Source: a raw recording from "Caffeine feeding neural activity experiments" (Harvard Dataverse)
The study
Five starved, tethered female Drosophila were imaged in 4-min trials before, during and after drinking sucrose alone (one fly), or sucrose with 8 mg/ml (one) or 40 mg/ml caffeine (three), to compare axon activity and behaviour. Controls are pre-feeding trials and the sucrose-only fly; trials of one fly are repeated measures.

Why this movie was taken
It is the feeding trial of high-caffeine fly 2, starved 21-23 h. The treadmill ball is lowered and a glass needle offers 40 mg/ml caffeine + 8 mg/ml sucrose; ingestion times are not logged. Top left: two-photon cross-section of the cervical connective (brain-nerve cord axons), dorsal up (inferred), pan-neuronal GCaMP6f green (calcium), tdTomato magenta (anatomy), not motion-corrected. Paired giant fibres lie at the dorsal midline. Top right: motion-corrected GCaMP dF/F: black 0 or less, blue 40%, red 100%, orange 200%, yellow 300%, white 400% or more; F0 is from this trial's dim frames; residual motion can mimic signal, mainly at edges. Bottom: synchronised side view, head right, time-averaged, so movement blurs. 243 frames, 0.986 s each, 0-239.5 s; 0.48 µm/px across, about 0.5 vertically (inferred).

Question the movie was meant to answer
Does calcium activity in the connective change during the feeding trial, where and when, and how does it relate to the fly's behaviour?

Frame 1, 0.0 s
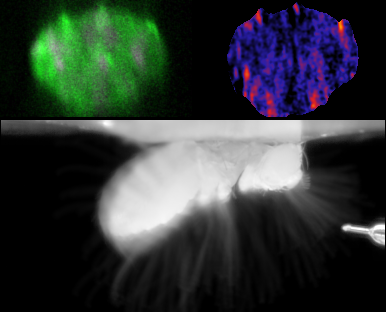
The cervical connective is the fly's neck cable. Descending axons carry the brain's commands for walking, grooming and posture to the ventral nerve cord, and ascending axons report limb and body state back to the brain. When these axons fire, calcium enters and GCaMP6f brightens, while tdTomato marks the anatomy regardless of activity. The experiment asks whether this traffic changes as a starved fly finds and drinks sugar laced with caffeine. Sugar on leg or mouthpart taste neurons normally drives proboscis extension and pumping. Caffeine tastes bitter to flies and can oppose feeding, and once absorbed it could alter neural excitability more slowly.

At the start the fly is not feeding: the needle tip stands clear of the head and no extended proboscis is visible. With no ball under them, the legs are probably flailing, since within one averaged frame they smear into a broad fan of positions. The connective is modestly active, mostly near or below 40% dF/F, with stronger patches of about 100-200% in ventrolateral and dorsolateral tracts on both sides. The ventral patches could be axons engaged by leg movement, but those at the rim are less certain because residual motion can mimic signal there. Neither the dorsal midline nor the central core stands out as broadly active.

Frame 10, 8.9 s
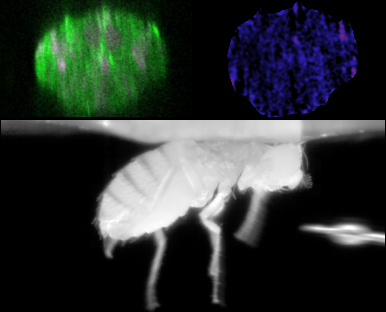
The fly stops struggling, and its neck-cable traffic falls with it, which strengthens the link between the ventrolateral signals and leg movement. The legs still sweep widely at 4 s, begin pausing in recognisable poses by 7.9 s and hang almost still at 8.9 s, with only the foreleg still slightly blurred. The ventrolateral axons weaken by about 5.9 s, while the legs are still moving, and the dorsolateral patch persists until 7.9 s. By 8.9 s almost the whole connective is below 40% dF/F. GCaMP6f decays too fast to explain a decline over seconds, so firing probably fell, in descending drive, ascending leg feedback or both. The unprocessed section also sharpens into fine streaks as the fly stills, so reduced tissue motion may account for part of the change, especially at the rim.

The needle moves closer late in this interval but touches neither legs nor mouthparts, and the proboscis stays retracted. Sugar or caffeine contact therefore cannot explain the quieting; a spontaneous pause or a reaction to the approaching needle could.

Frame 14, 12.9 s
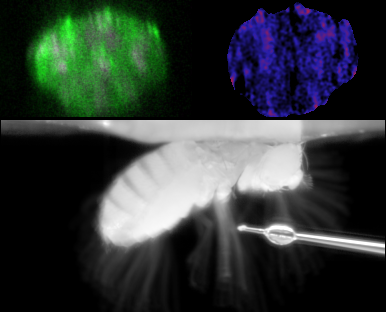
The fly holds still for about two seconds, then bursts back into struggling, and the connective's traffic returns with it. At 9.9-10.9 s the legs are motionless and nearly all axons are dim. The exceptions are two patches on the lateral rims that strengthen while the fly is still, so they do not track leg movement and could be a registration offset. By 11.9 s a faint leg smear appears behind the hindleg as small dorsal patches brighten. At 12.9 s the legs sweep in wide fans, some in front of the head, and bilateral dorsolateral bands reach roughly 40-100% dF/F while the midline stays dark. These interior bands fit renewed motor drive plus leg feedback, although the section also shifts and blurs. The restart engages dorsolateral tracts more than the ventrolateral ones highlighted earlier.

The needle now lies in focus beneath the head, among the sweeping legs. Leg touch or taste may have provoked the outburst, but contact is not resolved, and no proboscis extension or drinking is visible.

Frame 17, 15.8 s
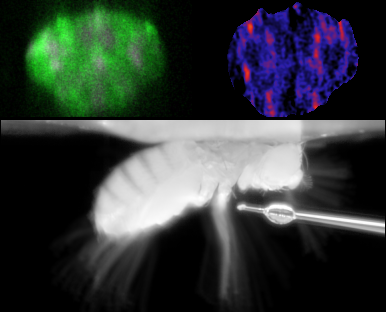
The fly makes a second, stronger bout of struggling after a lull of about a second, and connective activity again dips and recovers with leg movement. At 13.9 s the legs pause long enough to show distinct poses and most axons fall below 40% dF/F; by 14.8 s the legs sweep again and paired dorsolateral tracts brighten. By 15.8 s two ventral patches, one each side of the midline, reach about 100%, so the dorsolateral bias I noted at the restart was only transient. The abdomen also lifts, so trunk muscles probably join the effort, and the active tracts could carry that drive or its feedback. The midline stays mostly dim, arguing against a uniform brightness artefact, although the section blurs and the one-sided lateral patch is less secure.

The needle rises toward the head from 13.9 s, when a foreleg crosses it in side view. Leg touch could sustain the struggle, but this view cannot prove contact, and the proboscis remains retracted with no drinking visible.

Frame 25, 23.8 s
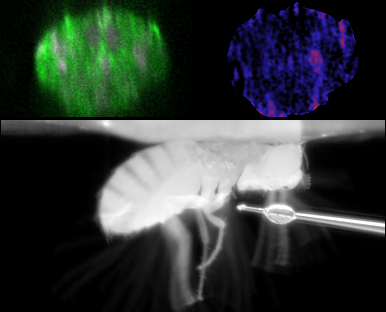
The fly keeps struggling for about seven seconds, then starts to wind down, and traffic in its neck cable falls before the legs are still. From 15.8 to 20.8 s the legs sweep continuously and the abdomen swings down. Interior tracts stay at roughly 40-100% dF/F or more, but the emphasis moves from the dorsolateral tract on one side to its partner by 18.8 s. This suggests that different axon groups join as the movement changes, though shifting tissue could contribute. By 22.8 s most tracts have dimmed while the legs still sweep, as in the first bout. Falling descending drive could explain that lead, as could weaker leg feedback.

At 23.8 s some legs hold clear poses while others, probably the forelegs, sweep below the head. One interior lateral patch remains active, perhaps serving this remaining movement. The needle stays put, so its advance cannot explain the slowdown. No drinking is resolved, although the leg smear could hide brief contact.

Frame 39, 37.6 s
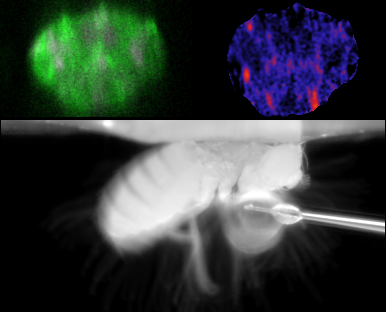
The fly's wind-down at 23.8 s was only a pause: by 25.7 s its legs sweep fully again while most of the connective stays near or below 40% dF/F. Flailing alone therefore predicts axon activity less well than I suggested earlier.

Activity builds from 26.7 s, first in one interior lateral tract that passes 100% dF/F at 27.7-28.7 s, then by about 31-34 s in central and ventrolateral bundles on both sides at roughly 100% or more. A slender appendage, probably a foreleg, comes to span from the head region to the needle in the same frame as the first rise, 26.7 s, and stays until about 33.6 s. Gripping or pushing could add load and touch feedback, alongside a change in descending drive. By 35.6 s the contact is gone and the tracts dim, although legs and abdomen still swing.

At 37.6 s a large drop of the caffeine-sucrose solution surrounds the needle tip beneath the head, blurred as if it formed or moved within the frame. Paired ventral patches brighten again. Leg or mouthpart taste is now plausible, but no proboscis extension or drinking is resolved, and this is too early to attribute anything to absorbed caffeine.

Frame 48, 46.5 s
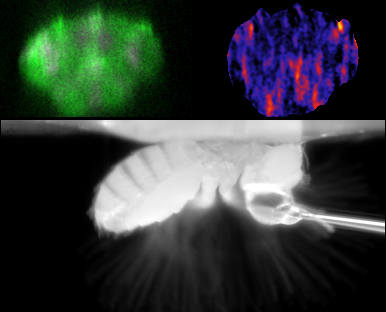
The fly now probably has the caffeine-sucrose drop against its underside, and its connective goes through another rise, dip and rise. At 39.6-40.6 s central and ventrolateral bundles reach roughly 100% dF/F or more while the hindlegs largely hold their poses, so hindleg flailing alone cannot explain this activity; drive to or feedback from the other legs, or touch and taste input, could.

By 41.6 s the liquid spreads along the leg bases and the legs slow. The lateral signals fade while a central patch lasts about a second longer. Most of the drop is gone by 43.5 s, too fast for drinking alone; liquid probably wetted the body or was drawn back.

From 45.5 s the legs sweep vigorously again, and the ventral and central bundles return on both sides of the midline. Bitter taste or wet legs could provoke this, but similar bouts preceded the drop. The dorsolateral rim is less trustworthy because the section shifts. The remaining drop lies against the ventral head, yet neither proboscis extension nor swallowing is resolved.

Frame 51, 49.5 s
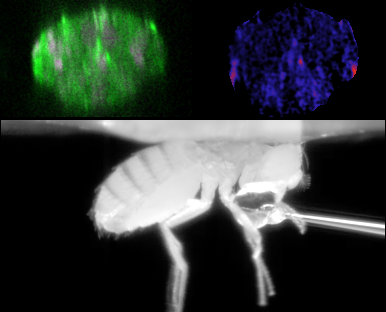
The fly stops struggling again, and its connective quiets almost in step. At 47.5 s the legs still sweep and the central and ventral bundles remain strong. At 48.5 s the leg fans fade around clear hindleg and nearer-leg poses as those bundles weaken, and by 49.5 s the visible legs are nearly still and most axons are below 40% dF/F. Unlike the first bout, activity does not clearly lead the legs here, so it could reflect loss of motor drive, leg feedback or both. The section also sharpens, so less tissue motion may contribute. A small central spot remains, and patches reappear on both lateral rims as in the earlier stillness, which again suggests posture-related input or a registration offset.

The caffeine-sucrose liquid now spans the ventral head, a leg and the needle. Sugar taste could favour standing still to drink, but similar pauses preceded the drop. The tissue linking head and liquid might be an extended proboscis or only wetted mouthparts, and swallowing is unresolved.

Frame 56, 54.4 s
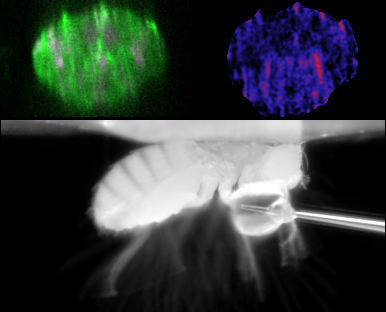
The fly holds still for about two more seconds, then bursts back into struggling while more caffeine-sucrose solution gathers under its head. Through 51.5 s the visible legs keep their poses and most axons stay below 40% dF/F. Faint paired ventral patches at 50.5 s are too brief to assign to taste or touch. At 52.5 s legs both hold poses and sweep, and the connective has risen only slightly. By 53.4-54.4 s central and ventrolateral bundles reach roughly 100% in places, more strongly on one side. The legs moved for only part of the 52.5 s frame, so the activity may have started with them; the order of descending drive and leg feedback cannot be read at about one second per frame.

The lateral-rim patches again persist in stillness and fade with movement, strengthening the case for a posture-related input or registration offset.

The liquid swells into a globe around the needle tip, so supply exceeds any drinking. Wetting or bitter taste could provoke the bout, but similar ones came earlier. The drop now covers the mouthpart region, making ingestion possible but unresolved.

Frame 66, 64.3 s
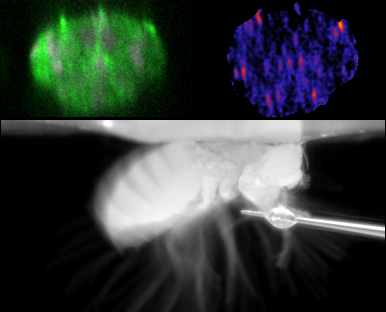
The fly keeps struggling for the whole interval, but its neck-cable traffic does not stay uniform. At 55.4-57.4 s one interior lateral tract reaches about 200% dF/F while most other axons stay dim, suggesting one-sided drive or leg feedback rather than a global rise. It lies where the tract that led the rise at 26.7-28.7 s lay, so the same axons were probably recruited twice. Activity then shifts centrally by 59.4 s and, at 61.4-62.3 s, spreads to central, ventral and dorsolateral bundles on both sides while legs sweep around and in front of the head. By 64.3 s it has weakened to scattered patches, although the legs and abdomen still move. The section smooths and shifts, so the bright dorsolateral rim is insecure. The lateral-rim patches of the earlier pauses are a different site, and they stay dim through this sweeping.

The caffeine-sucrose globe collapses after 57.4 s to a head-needle bridge, then to a small bead on the needle. Withdrawal or smearing over legs probably explains most of that loss; the narrow tissue above the bead could be proboscis or foreleg, so ingestion remains unproven.

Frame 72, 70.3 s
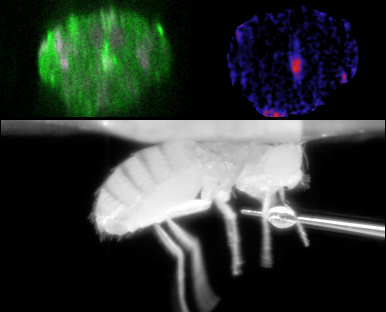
The fly brings this bout to a stop leg by leg, and a central axon bundle becomes active as the rest of the connective quiets. The abdomen lifts by 66.3 s. The near middle leg settles by 67.3 s and a foreleg by 68.3 s, while the hindlegs sweep until 69.3 s and almost stop at 70.3 s. Scattered central and ventrolateral signals last through 68.3 s, then most fall below 40% dF/F while the hindlegs are still sweeping, consistent with drive or feedback shrinking as fewer legs move.

At 70.3 s the midline core reaches about 100%, and raw GCaMP also brightens there. Since the legs are nearly still, this bundle may carry posture, touch, taste or a descending command rather than flailing; a fainter central spot appeared in the 49.5 s pause. The ventral-edge patch could be residual motion.

The narrow strand at the bead now looks more like a foreleg, because it continues below the needle. The bead barely shrinks and no proboscis extension is resolved, so drinking remains unproven.

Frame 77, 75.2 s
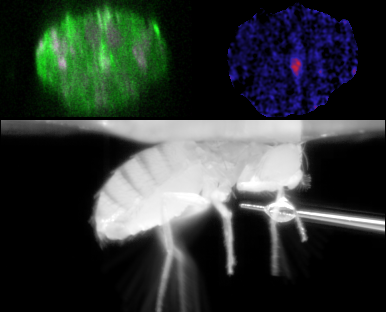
The fly stands with its forelegs against the needle and bead, and one midline axon bundle stays active while the rest of the connective is quiet. From 71.3 s a straight strand runs from the front of the head into the bead, drawing the liquid up into a peak, and a segment continues below the needle in line with it. This is therefore probably the far foreleg, not the proboscis, and the mouthparts stay folded under the head. Foreleg taste hairs could be sampling sugar and caffeine, but no drinking is visible and the bead does not clearly shrink.

The midline core peaks at 73.2 s, at about 100% dF/F or slightly more, then slips by 75.2 s to about two-thirds of that peak, while most axons remain below 40%. Foreleg taste or touch, or a command to hold still, could sustain it; it was already active at 70.3 s, so order gives no cause.

The legs are nearly still until the hindlegs sweep around 74.2 s and take a new pose by 75.2 s. The lateral tracts do not rise, so this movement differs from the earlier bouts. A faint diffuse rise from 73.2 s precedes the sweep but is too weak to interpret.

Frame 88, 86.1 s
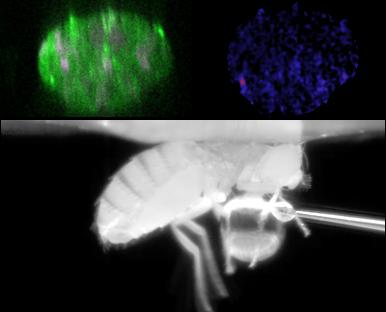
The midline axons lose most of their signal before the fly makes its first clear proboscis extension. The core fades steadily, to about half its 73 s peak by 76-77 s and below about 40% dF/F from 78.2 s, so the decline starts before the hindlegs sweep and the abdomen bends down at 79.2 s. A rounded structure appears briefly at the abdomen tip, perhaps extruded terminal segments or an expelled droplet. Most axons stay dim during this movement, so vigorous hindleg motion does not require a widespread connective response.

The proboscis unfolds at 79.2 s, and at 80.2-82.1 s a two-lobed, bristled tip rests against the needle near its opening. It then shortens but stays partly out to 84-85 s. The core lingers at about 40% through 81.2 s and is dim by 84.1 s, so it does not track extension. Small ventrolateral rim patches flicker on both sides meanwhile.

From 85.1 s a large caffeine-sucrose drop forms, and by 86.1 s it bathes the front legs and mouthparts as the hindlegs swing forward. The extension makes drinking likely, although the abdomen has not yet swollen.

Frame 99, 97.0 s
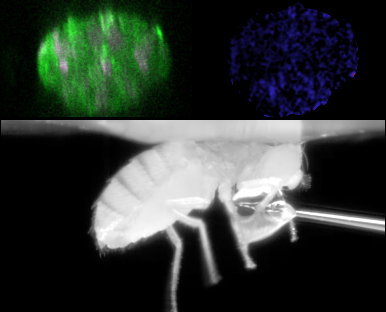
The fly is now probably drinking: it sits quietly with front legs and ventral head in the caffeine-sucrose solution while the drop shrinks and its abdomen begins to swell. The drop grows to 88.1 s, then dwindles steadily to 97.0 s, flattening toward the needle and leaving the leg bases. Over the same seconds the abdomen's side-view depth, flat until about 89 s, rises by about 6%. Loss of liquid and gain of girth together fit swallowing into the crop, the expandable food store, better than withdrawal into the needle. The mouthparts are hidden in the drop, so pumping itself is not seen.

The connective is about as silent as at any point so far. From 88.1 s nearly all axons stay below 40% dF/F in a stable, sharp section, and the midline core stays dim. A faint ventral haze at 88-91 s weakens by 93-95 s and is too slight to assign to taste or touch. The ventrolateral rim patches of 86.1 s fade by about 90 s. The rear legs blur briefly at 90.1 s, then make only slow adjustments, without a clear tract response.

Drinking therefore need not raise widespread neck traffic; local brain circuits could drive pumping.

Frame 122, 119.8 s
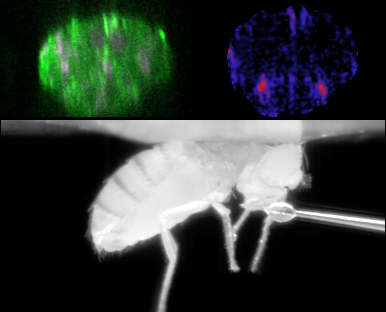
The fly empties the first drop of caffeine-sucrose and most of a second, and two small axon groups switch with this cycle in an otherwise quiet neck cable. The drop is down to a bead by 101.9 s, with the proboscis still at the needle; it folds away by about 106 s. A fresh drop appears with a leg sweep at 111.8 s and is largely gone by 118.8 s. The abdomen's side-view depth grows by about another 5%, so swallowing is the likeliest sink.

Ventrolateral patches on both lateral rims glow from 103.9 to 110.8 s, between the drops, and fade as the second arrives. Raw GCaMP rises there without a tdTomato change, so calcium is more likely than registration offset. Proboscis or neck posture, needle contact or loss of taste could drive them.

As the second drop runs out, different ventrolateral bundles, nearly mirror-symmetric and deeper in the section, rise from 117.8 s with a brief leg sweep. They peak near 100% dF/F at 119.8 s, joined by paired dorsal midline streaks, when the legs are still and mouthparts reach the nearly empty needle tip. Ascending neurons that report proboscis extension are known (PMC10076225), so probing is a plausible source, as are taste, posture and a descending command.

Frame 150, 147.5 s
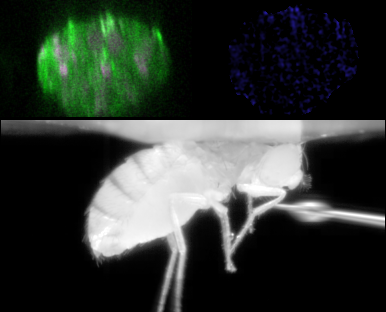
The fly swallows a third drop of caffeine-sucrose, and the mirror-paired bundles flicker on again as that drop runs out. They dim below 40% dF/F by 121.7 s, as the proboscis folds. Rim patches then hold on both sides until the third drop arrives at 128.7 s with a leg sweep, and fade within two seconds.

The liquid bathes the mouthparts, shrinks through 133.6 s and is gone by about 135.6 s, while the abdomen deepens by about 6% between 128.7 and 138.6 s, its fastest growth. At 135.6-137.6 s the extended proboscis bridges head and needle tip. At 136.6-137.6 s the mirror pair and dorsal midline streaks return at less than half their earlier strength, although the legs hold still, and stop as the proboscis retracts at 138.6 s. Two matching episodes tie this pattern to the end of a drink or to probing an empty tip; they do not show whether it is a command, feedback or taste. It is absent while liquid is plentiful, so wetting alone does not evoke it.

One rim patch then glows until about 146 s. By 147.5 s the needle is retreating and the fly stays calm, with nearly silent axons. Gut distension, which ends meals in flies (PMC7920550), could explain this, as could lost stimulation.

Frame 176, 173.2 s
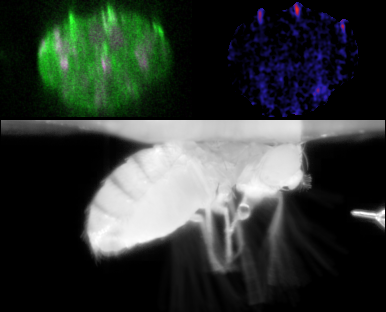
The fly rests for about 17 s after the needle leaves, its abdomen still swollen, then starts to extend its proboscis and move its legs with no needle in reach. The needle carries its bead away by 151.4 s, so that liquid was not drunk. Through 164.3 s the front and middle legs barely move, the hindlegs only drift, and the axons stay near baseline, so quiet legs and quiet neck traffic again coincide.

From 169.2 s the proboscis pushes down between the folded forelegs while the hindlegs sweep; by 173.2 s forelegs sweep too. A ring-like droplet then hangs near the foreleg bases, either clinging food or liquid brought back up from the crop. Proboscis extension without food could be searching, cleaning or handling such a droplet.

A faint ventral and central rise accompanies this, with no ventral patch above about 70% dF/F, much less than in the early bouts. Satiety, a different movement programme or absorbed caffeine could explain that. Three dorsal-edge spots reach about 100% on the brightest axon streaks. The whole section had slid about 4 µm dorsoventrally at 160-165 s in the still fly, perhaps from refocusing or gut movement, so residual motion there is possible.

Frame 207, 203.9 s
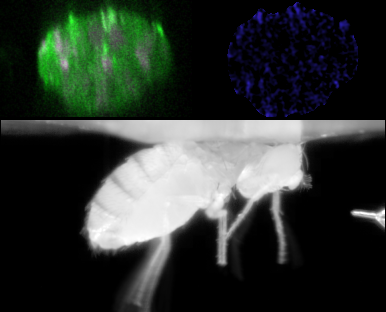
The fly extends its proboscis with a droplet at its tip, sweeps its legs for several seconds, then rests, and its neck cable stays close to baseline throughout. At 175.2-178.1 s the proboscis hangs below the head behind a posed foreleg, ending in a translucent droplet. From 179.1 to 187.0 s the legs sweep on and off and the proboscis moves with them until about 183 s; by 186-188 s it is folded and the free droplet is gone, reingested or shed. Flies full of liquid can bring crop fluid back to the mouth, so regurgitation is possible, as is food left on the mouthparts.

The sweeps at 180.1 and 183.1 s involve forelegs and hindlegs yet raise interior axons only faintly, again showing that wide leg movement and proboscis extension need not recruit the strong traffic of the early bouts. Three dorsal-edge signals return with these sweeps and at 203.9 s and are faint in the pauses. This links them to movement, but either axon activity or residual shift of those bright streaks could explain it.

The legs hold nearly steady at 188.0-198.9 s. One foreleg then comes to rest across the middle legs, and at 203.9 s the hindlegs sweep briefly. Satiety, fatigue, lost stimulation or caffeine could all produce this calmer state.

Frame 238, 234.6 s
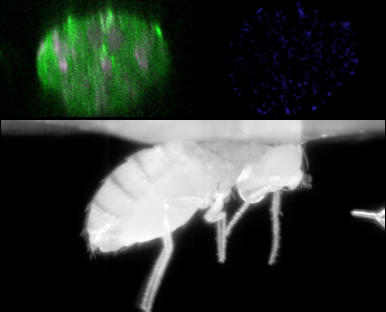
The fly settles into its longest visibly quiet stretch since the needle withdrew, and its neck cable stays near baseline. From 208.8 s the legs hold almost the same pose, one foreleg resting across the middle legs, with only slight hindleg drift.

The faint general rise at 203.9 s is gone by 208.8 s, consistent with weak motor drive or leg feedback ending with that movement. Later scattered flicker forms no sustained tract signal. A faint dorsal-edge spot at 234.6 s appears with the legs still, far weaker than the spots seen during sweeps, so it could be slight tonic activity or a small offset. The dorsal axons stay bright in raw GCaMP, but that is their resting brightness.

A translucent, bright-rimmed bulge beneath the head becomes clearer by 219.7 s and deepens slightly, although no needle is near. It is probably liquid held at the folded mouthparts, perhaps crop fluid brought back up, though a folded appendage could look similar. The abdomen stays enlarged, only about 3% below its peak depth. No visible arousal follows the meal, but satiety or fatigue could equally explain this rest, and the caffeine absorbed so far is unknown.

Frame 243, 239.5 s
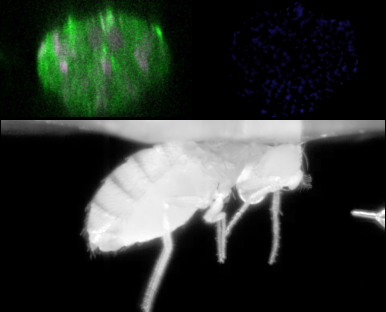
The fly ends the trial full and at rest, with its legs, abdomen and mouthparts holding the same posture and its neck-cable axons near baseline. Scattered interior flicker changes from frame to frame without forming a tract signal. Only a weak dorsal-midline edge spot recurs throughout, below about 40% dF/F; slight tonic activity or a small registration offset could explain it.

Across the movie, the strongest central, ventrolateral and dorsolateral traffic came with the early struggling, including bouts before the drop appeared. Later leg sweeps recruited much less, so activity depends on the kind of movement or the fly's state, not on leg motion alone. Ascending neurons mostly encode behavioural states such as walking and resting rather than joint angles (PMC10076225), which fits this loose coupling. These late frames are the dimmest and probably set much of F0, so near-zero dF/F does not mean silent axons.

The abdomen remains about 15% deeper than before the drops, so the fly almost certainly drank caffeine-sucrose. The late calm could reflect that meal, fatigue, loss of the needle or caffeine. This trial cannot separate them; comparison with the sucrose-only fly and this fly's other trials is needed.

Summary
The cervical connective carries descending motor commands and ascending leg and body feedback; calcium entry during axon firing brightens GCaMP6f. Between 0 and 70 s the starved fly alternated struggling with brief pauses. Ventrolateral, dorsolateral and, from about 33 s, central bundles often reached about 100% dF/F during struggling and mostly fell below 40% in pauses (8.9, 49.5 s), although some flailing evoked little. Caffeine-sucrose drops reached the head and legs from 37.6 s without visible swelling. A midline core was active from 70.3 s as the legs stopped, peaked at 73 s and faded to half by 76-77 s. The proboscis first clearly extended at 80 s. Three drops then came and went (85-102, 112-118, 129-136 s) while the abdomen's side-view depth grew by about 20% between 89 and 142 s, so the fly almost certainly drank. A mirror pair of ventrolateral bundles lit as the second and third drops ran out (119.8 and, more weakly, 137 s). The needle retreated by about 151 s. Later leg sweeps and proboscis extensions (169-187 s) evoked only faint interior signals, and the fly ended at rest.

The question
The movie answers this partly. Activity does change: widespread bilateral traffic accompanies early struggling (0-65 s); focal signals appear in near-stillness (midline core 70-77 s; mirror pair at the ends of two drops; rim pair between drops); near-baseline traffic accompanies drinking and late rest. The link with leg movement is real but loose: sweeps at 79, 111.8 and 180 s recruited little. Strong bouts preceded the first drop, so they were not caused by ingestion. Swelling timed to the drops, absent in this fly's unfed trial and present in the other two high-caffeine feeding trials, dates most intake to about 89-140 s. Pumping, volume and absorbed dose are unresolved, the quiet baseline also drifted down through the trial, and edge signals may be residual motion, so caffeine's effect is not answered. Dorsal midline streaks lit briefly with the mirror pair, but no sustained giant-fibre-region signal was evident.

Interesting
1. A mirror pair of ventrolateral bundles, with dorsal midline streaks, lit twice as a drop ran out and the proboscis reached the emptied needle, the second time with still legs. It may report proboscis probing or the end of a drink. I am fairly sure the pattern recurs, unsure of its meaning. Imaging proboscis-extension ascending neurons (known from PMC10076225) during timed, interrupted sips would test this.

2. A rim pair glowed between drops (104-111, 121-129 s) and went dark while liquid was at the mouth; one side glowed again at 139-146 s. Raw GCaMP changed without tdTomato, so calcium is likely. Proboscis or neck posture, needle touch or loss of taste could drive it. Offering a dry needle, water or sucrose while filming the proboscis would separate these.

3. The midline core lit for about 7 s as the fly stopped and stood with its forelegs on the needle, before any proboscis extension. Raw GCaMP rose strongly there without tdTomato. A stop or posture command or foreleg taste could explain it; cell-type-specific imaging and silencing would tell.

4. Similar-looking leg sweeps recruited much less traffic after the meal. Satiety, fatigue, caffeine or a different motor programme could uncouple them. Confidence is moderate, because averaging hides leg kinematics and F0 hides tonic firing. High-speed leg tracking in fed, unfed and sucrose-only flies, with F0 fixed across trials, would separate these.

